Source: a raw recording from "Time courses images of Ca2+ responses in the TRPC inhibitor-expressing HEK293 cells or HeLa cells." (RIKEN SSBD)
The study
The authors test 1-BP, a small-molecule TRPC3/6 inhibitor applied in the bath, on cytosolic Ca2+ in cultured human cells transfected with TRPC cation channels. ATP in Ca2+-free solution followed by extracellular Ca2+ is used to separate release from stores from entry across the plasma membrane.

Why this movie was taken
It is the inhibitor-free (DMSO vehicle) recording for TRPC7, one of several made to compare channels with and without inhibitor. HEK293 cells transfected with TRPC7 are loaded with Fura-2; which cells express the channel is not marked. Both panels show the same field. Left, grey: mean fluorescence of the two excitation channels. Right: their ratio (inferred 340/380 nm), log scale from blue (low Ca2+, 0.64) through cyan, green and yellow to red (high, 4.13); brightness follows dye fluorescence. Protocol: 100 µM ATP in Ca2+-free solution, then ATP with 2 mM Ca2+; the switch times were not recorded. 181 frames, 5 s apart (archive value), 0 to 15 min; pixel size unknown. Images were binned 2x2; the ratio was background-subtracted, lightly smoothed, comes from 8-bit exports, and is uncalibrated and not comparable between movies. Contrast is fixed.

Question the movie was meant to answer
Does cytosolic Ca2+ change in TRPC7-transfected cells during this protocol without inhibitor, and if so when, in which cells and how strongly?

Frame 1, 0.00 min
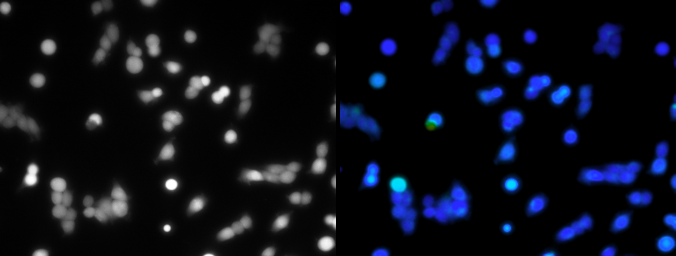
These HEK293 cells, scattered singly and in small clusters, are at rest, with pumps holding cytosolic Ca2+ low: nearly all show a Fura-2 ratio near the bottom of the scale. From other work, ATP acts on their endogenous P2Y receptors, which couple through Gq to phospholipase C. This enzyme splits PIP2 into IP3, which opens receptors on the endoplasmic reticulum and releases stored Ca2+, and diacylglycerol, which opens TRPC7, a non-selective cation channel in the plasma membrane. SERCA and plasma-membrane pumps then clear the Ca2+. ATP without external Ca2+ should therefore expose release alone, and restoring 2 mM Ca2+ should reveal entry, through TRPC7 but also through the native store-operated Orai channels.

TRPC7 can be active without agonist in other studies, yet no general elevation is evident here; if the bath already lacks Ca2+, such leak would be hidden. Resting levels are not uniform. A round cell beside the lower-left cluster sits higher, and a dim body attached to one isolated cell is higher still, perhaps a damaged cell, though weak dye makes its ratio less reliable. Neither identifies a TRPC7 expresser. Many cells are rounded, probably loosely attached, while others keep short tapered ends.

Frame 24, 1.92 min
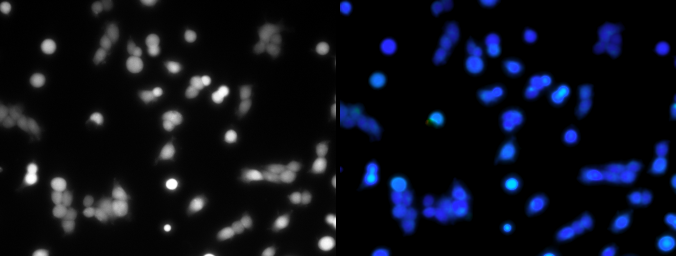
One round cell beside the lower-left cluster completes a solitary Ca2+ transient while the rest of the population stays at rest. Its Fura-2 ratio climbs to well above mid-scale by about 0.3 min, is falling by 0.7 min, and settles over the next minute below where it started. The earlier note's "higher resting level" for this cell was therefore probably part of this transient.

The slowing decline fits SERCA and plasma-membrane pumps clearing Ca2+. Touching neighbours do not follow, so no wave spreads, and with 100 µM ATP in the bath many cells should respond together; ATP has probably not arrived. Spontaneous store release could explain the transient, as could brief entry, including through TRPC7, if external Ca2+ is still present; one unmarked cell cannot decide.

The dim body on the isolated cell loses most of its fluorescence by 0.7 min, probably by leaking dye or detaching, while its partner remains low; the remnant's high ratio is unreliable.

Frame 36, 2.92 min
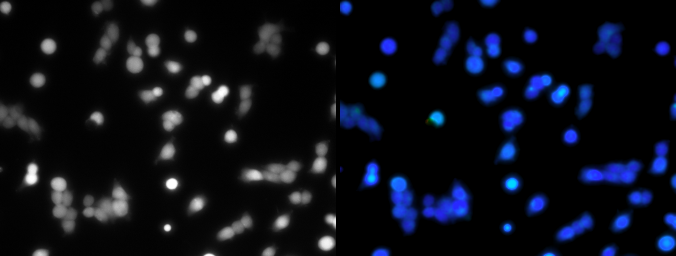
The HEK293 cells hold a steady resting state through this minute: no cell shows a clear Ca2+ rise, and the Fura-2 ratio stays near the bottom of the scale in nearly all of them. Ca2+ leak into the cytosol and its removal by pumps are therefore close to balance. The cell at the top of the lower-left cluster, which fired earlier, stays at its settled level without a second transient, so its event looks isolated so far rather than part of a regular oscillation.

Small differences between cells also persist, with a few rounded single cells staying slightly above their neighbours. Such stable offsets could reflect real differences in resting Ca2+, including some constitutive TRPC7 leak, or differences in dye loading and cell thickness; without an expression marker they cannot be assigned. The continued absence of any shared response supports the view that ATP has probably not yet reached the cells, making this the baseline for what follows.

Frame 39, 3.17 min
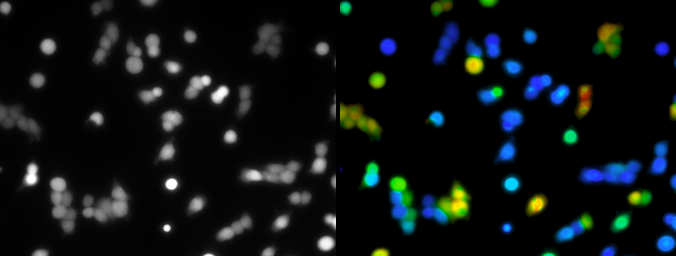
The HEK293 cells begin their shared response to ATP: all are at rest at 3.00 min, but within 5 s several well-separated single cells and clusters show a rising Fura-2 ratio, and by 3.17 min many more have joined. Such an abrupt, scattered onset fits ATP reaching the whole field, with P2Y receptors driving IP3-dependent release from the endoplasmic reticulum. If the protocol began in Ca2+-free solution, this rise is store release, and TRPC7 can add little.

Latency and strength vary even between touching cells. In the lower-left group, one cell leads and its neighbours follow, while others stay low; differing receptor number or IP3 sensitivity could explain this, and local spread is possible. The strongest rise is in a small, dim, attached group on the right, whereas the long right-hand cluster and central clump have barely moved. The cell that fired earlier rises again, so its stores were probably not exhausted.

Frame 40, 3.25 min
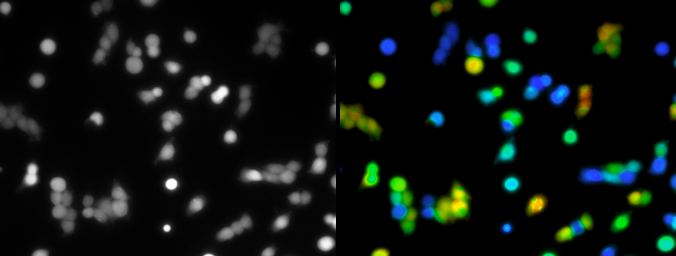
The ATP response is still recruiting cells: within these 5 s, the Fura-2 ratio jumps in most of the central clump, the tailed cell below it, several single cells and part of the long right-hand cluster. The clump and cluster were therefore late rather than unresponsive. A delay followed by a steep rise is what IP3 receptors are known to give, since IP3 must reach a threshold before Ca2+ amplifies its own release; uneven ATP arrival could add to the spread.

Each cell appears to cross that threshold on its own. In the clump, one cell stays low against raised neighbours, and low cells also persist in the long cluster, so Ca2+ is not passing freely between touching cells on this timescale. Early responders mostly hold their level, suggesting that release and clearance are briefly close to balance. A few of the brightest cells look low partly because their centres exceed the detector range: the bright round cell in the lower centre is rising at its rim, so it does release Ca2+, whereas the bright pair on the upper central group stays low at its rim too. None of this identifies TRPC7 activity.

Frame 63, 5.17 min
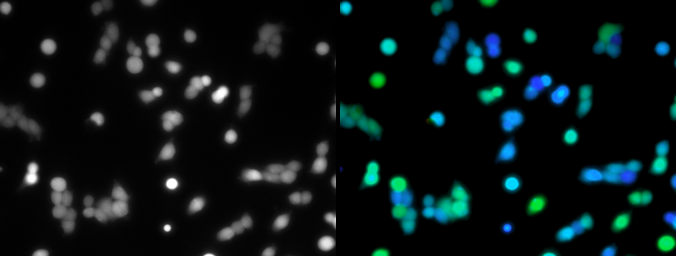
The HEK293 cells now clear Ca2+ faster than they release it. The early, strong responders are already falling by 3.6 min, and by 5.17 min most cells have drifted to the lower part of the Fura-2 scale, with the central clump and tailed cell near rest. SERCA and plasma-membrane pumps probably drive this as stores run down. The lack of a high population plateau despite presumably continuing ATP fits a Ca2+-free bath, which would deny TRPC7 and Orai channels Ca2+ to carry.

Recruitment overlaps this decline. At about 3.67 min two touching cells of the three-cell chain near the upper left jump within the same 5 s, as does a touching pair in the lower-left group; the chain's third cell follows only some 25 s later. The middle cell of the lower chain joins near 4.2 min, and a late lower-left cell peaks around 4.5 min while its neighbours fall. Touching cells can therefore respond together, perhaps through local spread, but long lags show that each mostly keeps its own threshold.

Several single cells and the top cell of the lower-left cluster recover slowly, perhaps through weaker clearance. A few cells, including one in the long right-hand cluster, never clearly respond.

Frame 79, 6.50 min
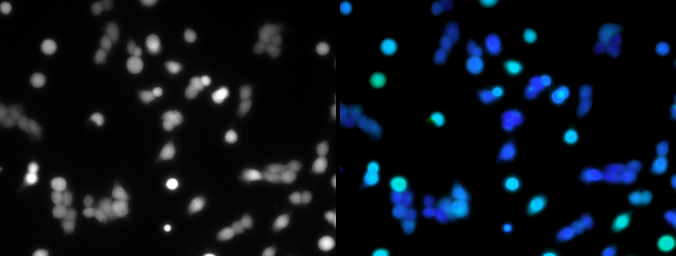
Clearance keeps winning across the HEK293 population, taking the ATP-evoked Ca2+ signal down smoothly with no second shared rise. The clump at the upper right, the left-edge group and the long right-hand cluster are near the bottom of the Fura-2 scale by 6.50 min. A decline this general, with ATP presumably still present, fits emptying stores and pumps exporting Ca2+ from cells bathed without it. Emptied stores should by now have activated STIM1 and Orai; if external Ca2+ is still absent, neither Orai nor TRPC7 can show itself.

Recovery rate varies from cell to cell. In the lower-left cluster, the late responder drops steeply by about 5.6 min, while the top cell falls slowly and remains the highest there. Several rounded single cells also lag. One laggard at the left is only moderately bright, so heavy dye buffering alone cannot explain slow recovery; weaker pumping or prolonged release probably contributes. The isolated cell with the dim remnant does not fall, and may drift slightly upward, suggesting poor Ca2+ control.

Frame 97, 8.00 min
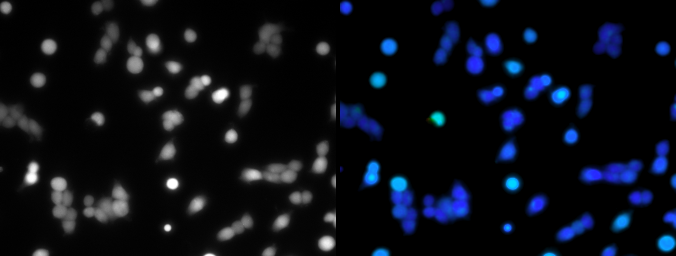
Even the slow HEK293 cells are now returning toward rest, so their pumps still work and were simply lagging. The left-hand round cell, the top cell of the lower-left cluster, the large cell at the lower right and the spindle-shaped cell near it all fall steadily in Fura-2 ratio, without steps or oscillations. Most clusters are already low and change little. The laggards' dye fluorescence looks steady, so dye loss is unlikely to explain their fall. No cells rise together, so there is no sign yet of restored external Ca2+, and TRPC7 and Orai entry remain untested.

The brightly loaded round cell in the lower centre seems to fall little, but its centre exceeds the detector range and cannot report; its readable rim is still declining, so it too is probably a slow recoverer.

The isolated cell with the dim remnant goes the other way, creeping slightly upward. If the bath is Ca2+-free, internal leak or failing pumps are likelier than TRPC7 entry, though signal from the remnant may bias its ratio.

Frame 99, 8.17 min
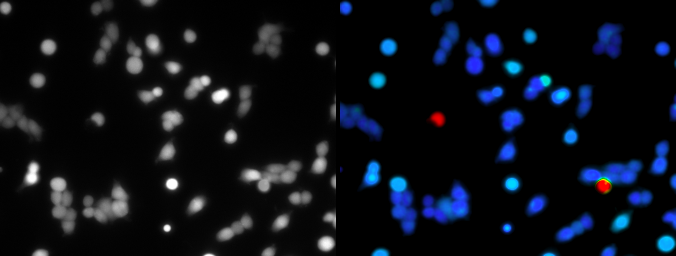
The external Ca2+ switch has probably just reached the HEK293 cells, and entry begins in a few of them. The isolated cell with the dim remnant jumps from about a quarter of the Fura-2 scale to near its top within 5 s and is at the limit by 8.17 min, when the small round cell on the upper central group also rises. The long right-hand cluster and several other cells lift slightly, though most remain low. With stores presumably depleted, influx through Orai or TRPC7 is the likeliest source. The isolated cell's extreme jump, after an upward creep and no clear response to ATP, now favours an already permeable plasma membrane over the internal leak suggested earlier, though strong TRPC7 expression could also explain it.

Fluid movement supports a bath change: a loose cell streaks past the lower chain at 8.08 min, and a round cell appears against the long cluster by 8.17 min. The newcomer's high ratio may reflect motion between excitations, so it is not yet evidence of entry.

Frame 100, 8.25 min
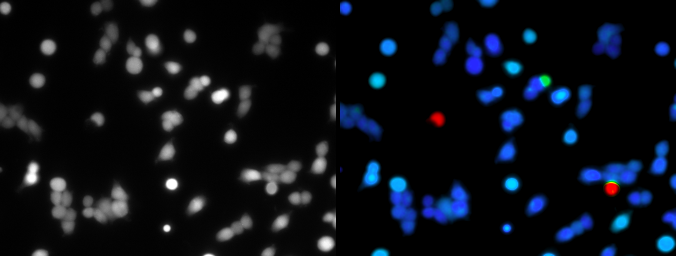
Ca2+ entry is building unevenly across the HEK293 population. The small round cell on the upper central group climbs again, reaching about mid-scale, while the partners it touches stay near rest. They share the same bath, so the difference must lie in the cells: more open TRPC7 or Orai channels, weaker pumping, or a leakier membrane. Strong TRPC7 expression is plausible but unmarked. About a third of the other cells have also begun a very small lift, clearest in the dim pair at the top edge, and including the central clump; this suggests that slower entry is starting, while the rest hold still.

The isolated cell stays at the top of the Fura-2 scale, so its pumps are not countering the load.

The newcomer slides further along the long cluster. Its interior stays uniformly at the top of the scale, making truly high Ca2+ likelier than a motion error, probably in a detached, damaged cell that still retains dye. The cells it touches do not follow.

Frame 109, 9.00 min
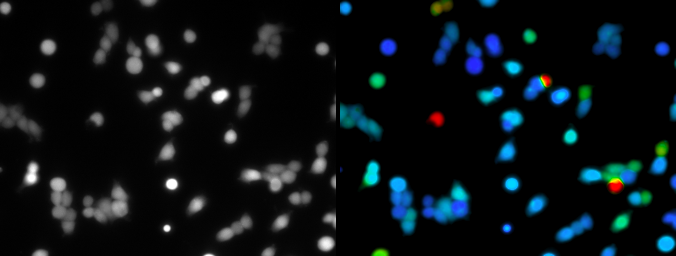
Ca2+ entry now spreads through much of the HEK293 population as a slow ramp. In a typical cell the ratio climbs about ten times more slowly than it jumped after ATP. This argues against another burst of IP3-driven release and for graded influx as external Ca2+ returns; gradual bath exchange or progressive channel opening could also set the pace. The dim pair at the top edge leads, rising from low to upper-scale Fura-2 ratios by about 8.7 min, while the small round cell on the upper central group climbs to the top. Most of the long right-hand cluster, several nearby pairs and the spindle-shaped cell then rise toward mid-scale and are still climbing at 9.00 min.

Entry differs sharply between touching cells: in three right-hand pairs one partner leads, and one cell of the long cluster stays low. Of two round cells at upper left, one rises while the other drifts down, so Ca2+ is not entering all cells alike. Uneven TRPC7 expression could explain this, but so could variable Orai entry or clearance. Without an inhibitor or untransfected comparison, TRPC7's share is unresolved.

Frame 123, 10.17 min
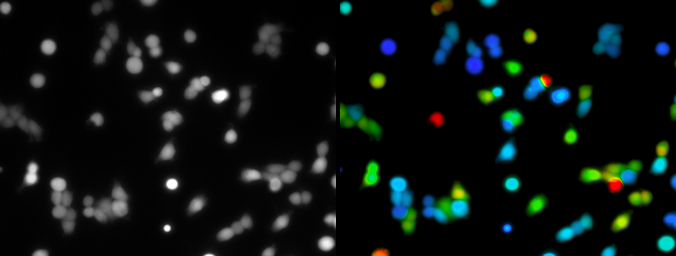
Ca2+ entry still outpaces removal in many HEK293 cells, so the ramp after the presumed return of external Ca2+ grows and recruits further cells. The Fura-2 ratio reaches mid- to upper-scale in the left-edge group, the pointed cell of the lower-left group and most of the long right-hand cluster, whose bright end cell joins late; a cell cut by the bottom edge goes higher still, close to the scale limit. In the lower-right pair, the lagging partner catches up by about 9.75 min, so some earlier contrasts were differences in timing. Other cells slow down: the raised part of the central clump changes little after about 9.6 min, suggesting that pumps, or channel inactivation, are balancing influx.

The clump at the upper right and several round cells near the top stay low despite sharing the bath, and low cells persist beside raised ones. Patchy TRPC7 expression would produce this, but so would uneven Orai entry or clearance. The brightly loaded lower-centre cell rises at its rim; its centre exceeds the detector range, so its true rise is underestimated. The isolated cell and the newcomer remain at the scale limit, so further increases there would be hidden.

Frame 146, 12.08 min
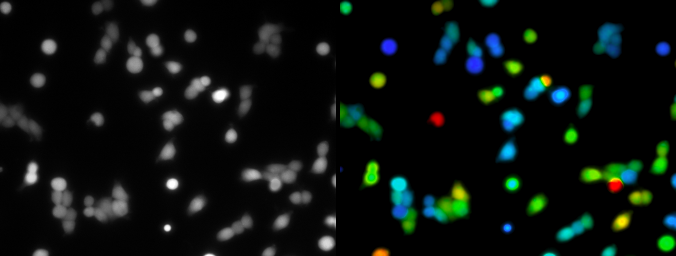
Ca2+ entry and removal are approaching balance across the HEK293 population, but individual cells reach that point at different times. Early responders pass their peak: the raised central clump and the strongest part of the long right-hand cluster decline gradually, while the small round cell on the upper central group drops just below the scale limit. Late cells still load. In the lower-left group, the large round cell rises mainly before 11 min and then levels off, while its pointed neighbour peaks around 11–11.4 min and falls. One small cell of the upper-right clump climbs to near mid-scale by about 11.3 min while the cells it touches stay low.

With Ca2+ presumably still outside, decline suggests reduced influx or stronger pumping. Receptor desensitization, channel inactivation, or store refilling that closes Orai could contribute; TRPC7's share remains unresolved. Most other cells that stayed low remain so.

In the bright lower-centre cell, the rim rises to mid-scale around a centre that the detector cannot follow, so this cell also takes up Ca2+.

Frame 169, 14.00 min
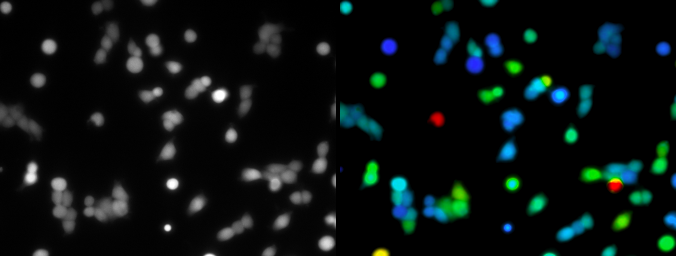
Ca2+ removal now exceeds entry across most of the responding HEK293 cells, so the balance I described earlier was a turning point rather than a lasting plateau. The Fura-2 ratio falls smoothly in well-separated cells: the spindle-shaped cell, the lower-right pair, the left-edge group and the small round cell on the upper central group. Dye fluorescence holds steady, making dye loss an unlikely cause. With external Ca2+ presumably still present, reduced influx is likely. In other work, loss of PIP2 shuts TRPC3/6/7 channels even while diacylglycerol is present (PMC9232555), so prolonged phospholipase C activity could limit TRPC7; receptor desensitization, Orai closure as stores refill, or stronger pumping would look similar.

Rates still differ between touching cells. In the long right-hand cluster, the middle drops toward the low range while the bright end cell stays near mid-scale, and the lower-left group also remains raised, suggesting continued entry there. The isolated cell and the newcomer stay at the scale limit without recovering, consistent with membrane damage, while the newcomer's neighbours decline, so its load does not spread.

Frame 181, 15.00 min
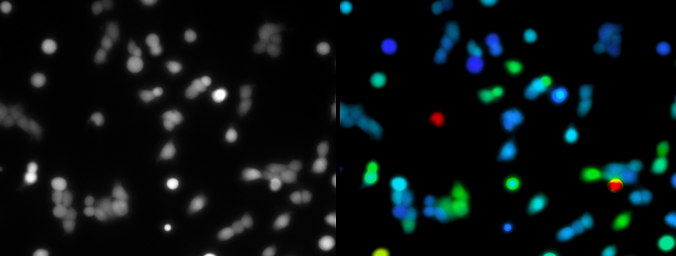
Removal of Ca2+ keeps outpacing entry, and the HEK293 population ends the recording only partly recovered. The dim pair at the top edge, which led the entry ramp, loses most of its remaining elevation between about 14.2 and 14.8 min but ends above its level before entry. The pair below the long right-hand cluster and the drop-shaped single cell also fall smoothly to low ratios, showing that their pumps still work. The cluster's bright end cell barely changes and the raised lower-left cells fall only slightly, so influx probably persists there, or clearance is weaker. The isolated cell and the newcomer never leave the scale limit, still best explained by damage.

Without inhibitor, then, cytosolic Ca2+ rose twice: a rapid ATP response near 3 min, probably store release, and a slower, patchy and transient rise from about 8 min, probably entry. That patchiness would suit uneven TRPC7 expression, but Orai entry and differences in clearance remain alternatives; this recording alone cannot separate them.

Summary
HEK293 cells keep cytosolic Ca2+ low with pumps. ATP is known to act on P2Y receptors, which produce IP3 to release stored Ca2+ and diacylglycerol to open TRPC7. Most cells rested until 3.0 min, apart from one solitary transient peaking before 0.3 min. From about 3.1 min many cells rose within seconds of one another, each with its own delay and a few only after 3.6 min, probably as IP3 receptors emptied the endoplasmic reticulum. Most then recovered by 8.0 min without a shared plateau, as expected in a Ca2+-free bath.

From about 8.1 min a second rise began, about ten times slower per cell, probably because external Ca2+ returned and entered through open TRPC7, Orai or both. It recruited cells unevenly, peaked mostly between 10 and 12 min, and mostly declined by 15 min, although some cells stayed raised. Touching cells often differed, so each cell largely set its own balance of release, entry and clearance. The switch times are inferred from these responses; a TRPC3 recording from the same dataset shows the same two-step timing, which supports a protocol-driven cause but also means the pattern is not unique to TRPC7.

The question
The movie answers this partly. Cytosolic Ca2+ clearly changes, twice. The frame at 3.25 min, against 0.00 min, shows the first rise in most cells, many reaching mid- to upper-scale Fura-2 ratios. The 8.00 min frame shows recovery, and 10.17 min shows the second rise: mid- to upper-scale in the left-edge group, much of the long right-hand cluster and several pairs and single cells, but small or absent in others. At 15.00 min recovery is incomplete.

Strength is only relative, because the ratio is uncalibrated, some cells reach the scale limit and the centres of a few very bright cells exceed the detector range. TRPC7-expressing cells are unmarked, and this recording has no untransfected or inhibitor comparison, so entry cannot be assigned to TRPC7.

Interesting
1. Release and entry are dissociated. Most of the clump at the upper right and a large round cell near the top respond strongly at 3.25 min but stay low at 10.17 min; the small round cell on the upper central group responds late and weakly to ATP (near 3.6–3.9 min) but reaches the top of the scale during entry. Across the cells, release strength predicts entry poorly at best, perhaps because TRPC7 expression is patchy. The pattern is clear, the cause uncertain. Tagged TRPC7, an Orai blocker and Mn2+ quench would test it.

2. Entry fades in most responders but persists in the long cluster's bright end cell and part of the lower-left group. Channel inactivation, including through PIP2 loss, store refilling or stronger pumping could explain fading. I am moderately confident of the difference. Removing external Ca2+ late would separate influx from clearance; holding PIP2 up, or inhibiting PKC or calmodulin, would test TRPC7 inactivation.

3. The isolated cell reaches the scale limit within 5–10 s at the presumed Ca2+ return and never recovers. It had crept upward since before ATP and did not clearly respond to ATP. Membrane damage is likely, strong TRPC7 expression possible. Propidium iodide with an expression tag would distinguish them.

